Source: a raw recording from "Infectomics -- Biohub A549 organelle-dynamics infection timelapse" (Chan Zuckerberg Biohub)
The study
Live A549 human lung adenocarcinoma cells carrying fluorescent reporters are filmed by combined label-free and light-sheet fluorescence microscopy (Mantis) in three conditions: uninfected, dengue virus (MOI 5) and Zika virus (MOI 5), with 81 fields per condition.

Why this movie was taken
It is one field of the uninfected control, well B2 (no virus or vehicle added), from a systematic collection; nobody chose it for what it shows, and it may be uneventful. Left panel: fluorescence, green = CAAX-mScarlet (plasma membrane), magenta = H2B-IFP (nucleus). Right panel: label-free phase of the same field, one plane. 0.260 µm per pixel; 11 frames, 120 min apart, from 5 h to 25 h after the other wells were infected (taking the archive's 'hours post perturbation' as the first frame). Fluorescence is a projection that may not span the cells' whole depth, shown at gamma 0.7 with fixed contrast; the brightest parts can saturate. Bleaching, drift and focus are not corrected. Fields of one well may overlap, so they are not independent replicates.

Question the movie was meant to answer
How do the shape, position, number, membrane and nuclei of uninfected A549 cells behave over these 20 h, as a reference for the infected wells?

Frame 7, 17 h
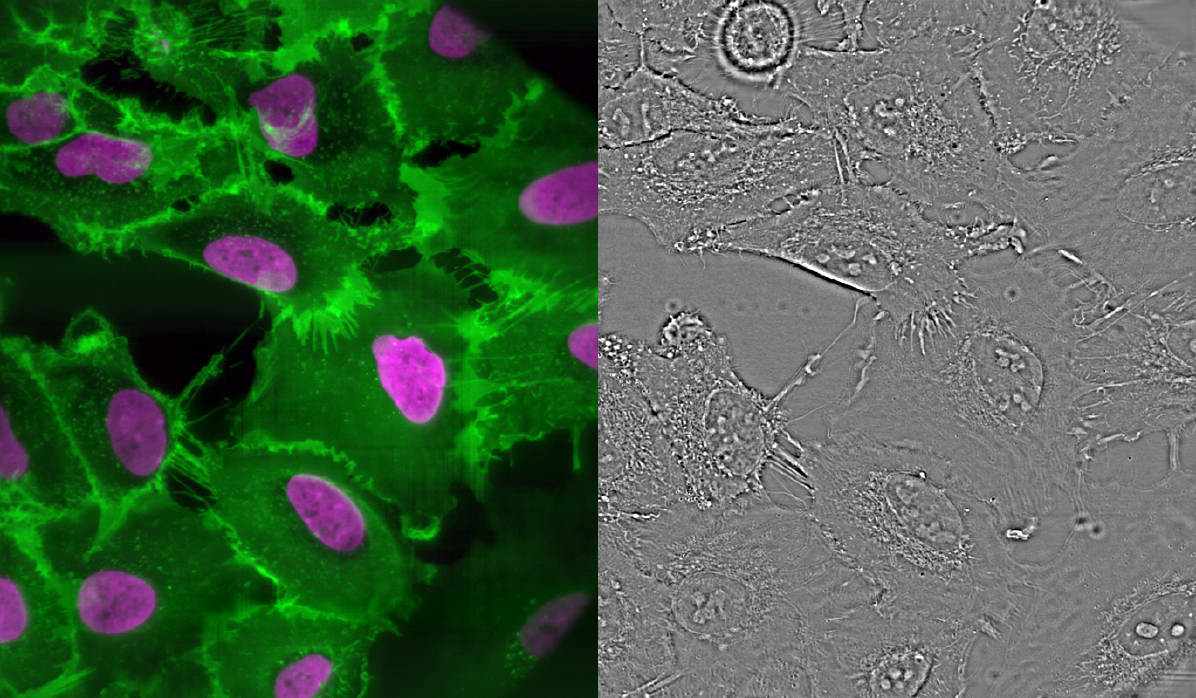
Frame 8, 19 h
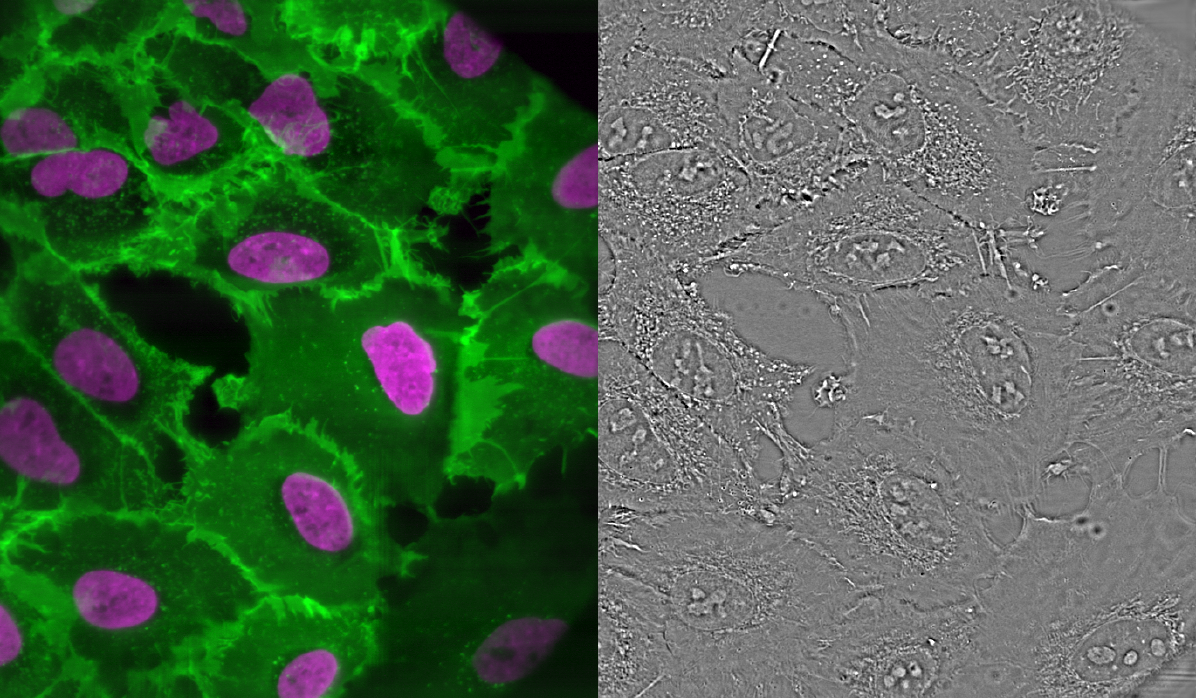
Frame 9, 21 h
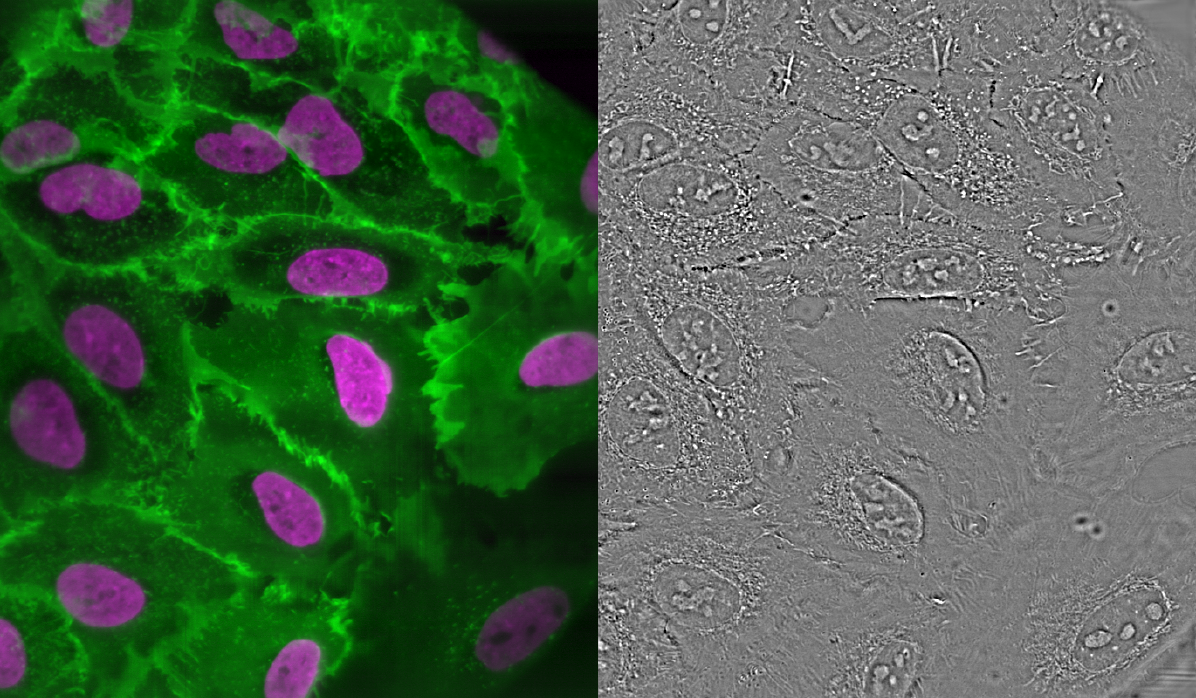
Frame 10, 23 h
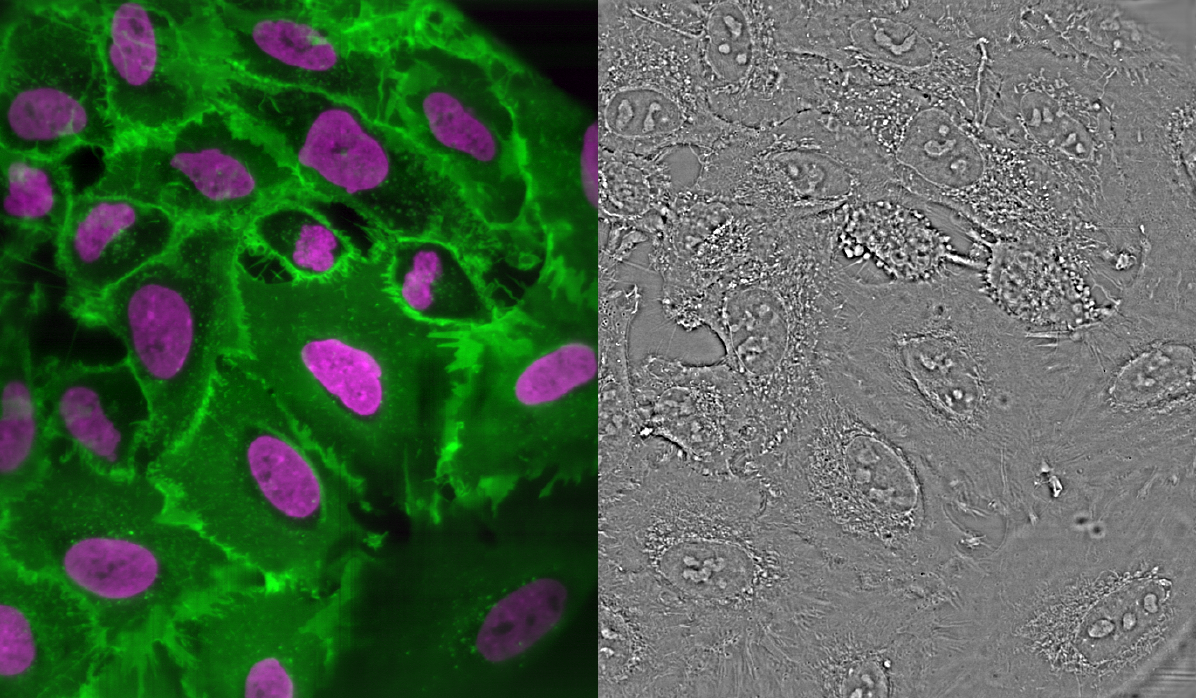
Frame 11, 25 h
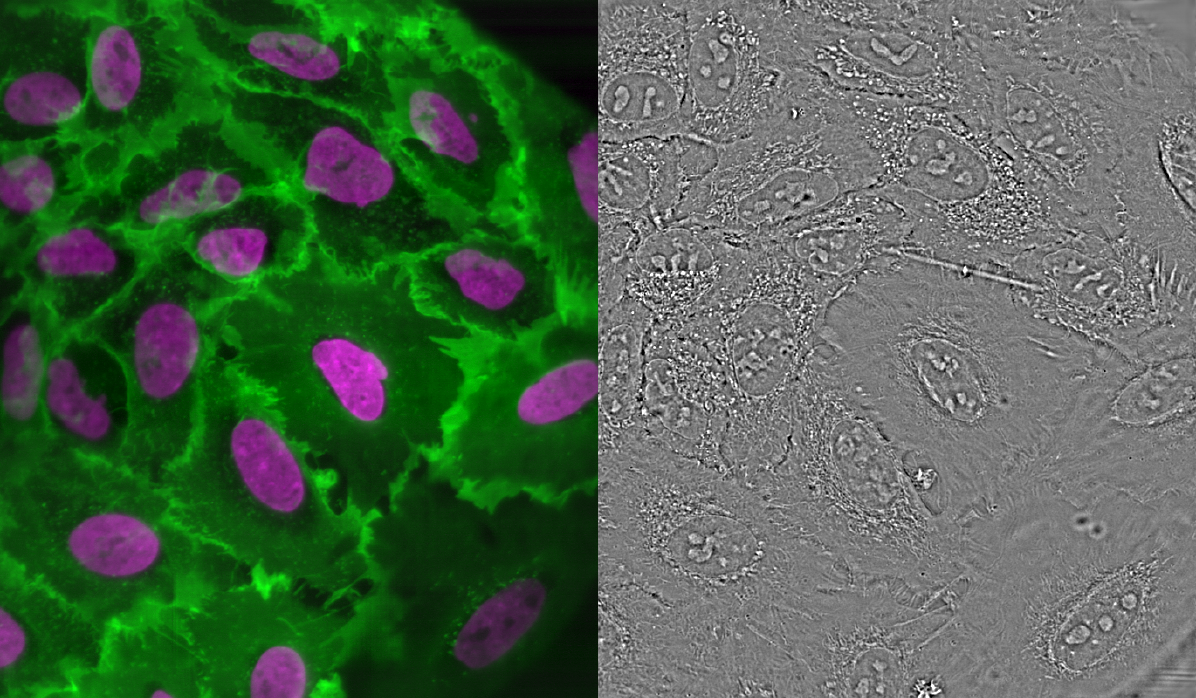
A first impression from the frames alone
Sister cells respread and crawl in opposite directions while a taut strand, possibly an uncut intercellular bridge, still joins them and neighbours fill the space between. Seen: short parallel phase-dense strands join the daughters at 23 h. At 25 h a straight strand of about 41 µm with a midway dense spot runs between them, while both have flattened and their nuclei have moved apart to about 66 µm. CAAX shows neighbour membrane between the sisters but no separate line along the strand. Known: abscission can lag mitotic exit, and pulling on a bridge can affect its timing. Inference: G1 respreading, nucleolus reassembly and neighbour intercalation may all have preceded the final cut, with the bridge lying over other cells. A retraction fibre remains possible.

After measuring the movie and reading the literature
Sister cells crawl apart, still joined by thread
In one division of a lung cancer cell, the two daughters had flattened and moved apart two to four hours later, yet a straight thread about 40 micrometres long with a bead at its middle still ran between them, most likely the connection left over from cell division, though whether it was still uncut could not be tested.

When an animal cell divides, its daughters stay joined by a thin bridge carrying a dense midbody until it is cut. The first reader saw two sister A549 cells that had flattened and separated while a strand still seemed to connect them. The decisive tests cannot be run here: there is no tubulin or midbody marker, only one phase plane, and no frame after 25 h.

The strand itself is real, in one sister pair. At 25 h it runs straight for 40-42 µm between the sisters, with ridge contrast of 101 grey levels against at most 26 in 3,637 random lines. A saturated bead sits 51% of the way along. At 23 h a strand of about 11-12 µm joined the facing poles of the rounded daughters at nearly the same angle, its midpoint about 1.6 µm from the later bead. The other 'parallel' strand follows a neighbour's edge. Nuclear separation rose from 28.7 to 65.7 µm, nuclei enlarged and nucleoli appeared. The presumed mother was in interphase at 21 h, so the link is 2 to 4 h old.

The best explanation is a lengthened cytokinetic bridge with its midbody, at about 85% (inference). B_2_001001 shows two shorter beaded strands at frame 6 near a site of mitosis, one CAAX-positive over bare substrate. Of about 10 early sister pairs recognised by eye, 1 has a long beaded strand; none of the 5 other movies repeats it.

Several results speak against or limit this reading. CAAX shows no line along the strand. No bead was recognised at 23 h. Phase drops to background or below beside the bead, which may be halo or a cut. B_2_004008 frame 8 has a 38 µm beadless strand without a recognised sister pair, and the line search ranks it above this one. So a straight phase line alone proves nothing; 'taut' and 'uncut' (about 70%) remain untested.

Neighbour membrane borders and crosses the line, but CAAX is a projection and could overlay cells at different heights. Whether the bridge lies above them is unknown. The phase strand cannot come from projection, though filtering may shape its dark flanks.

The record has no paper. The biology is familiar: the review PMC9730121 describes daughters that migrate apart and tense the bridge, with later cutting of straight, tensed bridges in HeLa. Microtubule bridges last 1.5±0.5 h in HeLa and 8.2±3.8 h in naive mouse ES cells. What is left is one measured A549 case of unusual-looking length among neighbours. Other planes of the archive's phase volume would be the cheapest next test.

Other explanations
1. Retraction fibre or folded membrane edge with chance debris at the middle: about 10%. For: B_2_004008 frame 8 has a 38 µm beadless strand, no CAAX line, no recognised sister pair; no CAAX line here either. Against: sister endpoints, central bead, earlier strand at the same site.
2. Bridge already severed beside the bead and not yet retracted: about 25%, a variant of the main reading. For: phase falls to background or below beside the bead. Against: both halves collinear and straight; the dip may be halo. Not tested.
3. Chromatin bridge: under 2% for a thick thread; H2B on the strand equals its flanks. An ultrafine thread is not testable.
4. Newly formed nanotube: about 2%; the 23 h strand at the same place argues against.
5. Noise, fixed-pattern or splicing artefact: under 1%.

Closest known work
Nearest: PMC9730121 (opened), a review citing Lafaurie-Janvore 2013 and Burton & Taylor 1997. Daughters respread, migrate apart and pull on the bridge; straight, tensed bridges and fast separation go with delayed abscission in HeLa. Same: straight bridge, separating daughters. Differs: HeLa/3T3, with tubulin and force measurements. Left as new: only this one measured case (about 41 µm, 2-4 h) in A549 among neighbours.
PMC7594744 (opened): microtubule bridges last 1.5±0.5 h in HeLa and 8.2±3.8 h in naive mouse ES cells. Differs: cell type, tubulin readout.
PMC5823655 (opened): fibroblast bridges broken by migration traction; adherent cells normally divide in 2-3 h. Differs: suspension then replating.
PMC7142149 (opened): traction may sever bridges in fibroblasts without Cep55/ESCRT. Differs: knockout cells, stained bridges.
PMC3909275 (opened): anillin-septin bridge elongation in HeLa, a few µm. Differs: early maturation.
PMC8034978 (not opened, abstract): zebrafish epithelium, persistent bridges torn open when abscission fails.
No A549 report of this length was found.

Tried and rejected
Noise and fixed pattern rejected (random lines and earlier frames). Thick chromatin thread rejected on H2B.
Measurements against or neutral: CAAX search along the strand found no line; CAAX does show a beaded strand over bare substrate elsewhere, so absence over bright neighbour membrane is weak but real counter-evidence. The ridge on the same line at 23 h (16.3) slightly exceeds the random 99th percentile. The automatic straight-line search gave no output first; rerun as a check it ranked other edges and the beadless B_2_004008 strand above this one (63.5 against up to 70.9), so ridge strength does not identify a bridge. That search did not pick out the short beaded strands, which were found by eye.
Not run: comparing the dip beside this bead with that beside the B_2_001001 beads.
Raw-data handling: CAAX is a projection that may miss the strand's height and can overlay membranes from different heights, so apparent 'filling between' could be overlap. Phase is one reconstructed plane; its filtering gives dark flanks and possibly the dip beside the bead, and part of the strand outside the plane would be lost. Projection cannot create the phase strand, as the phase is not projected. The 2 h interval means identity of the 23 h and 25 h strands is inferred.

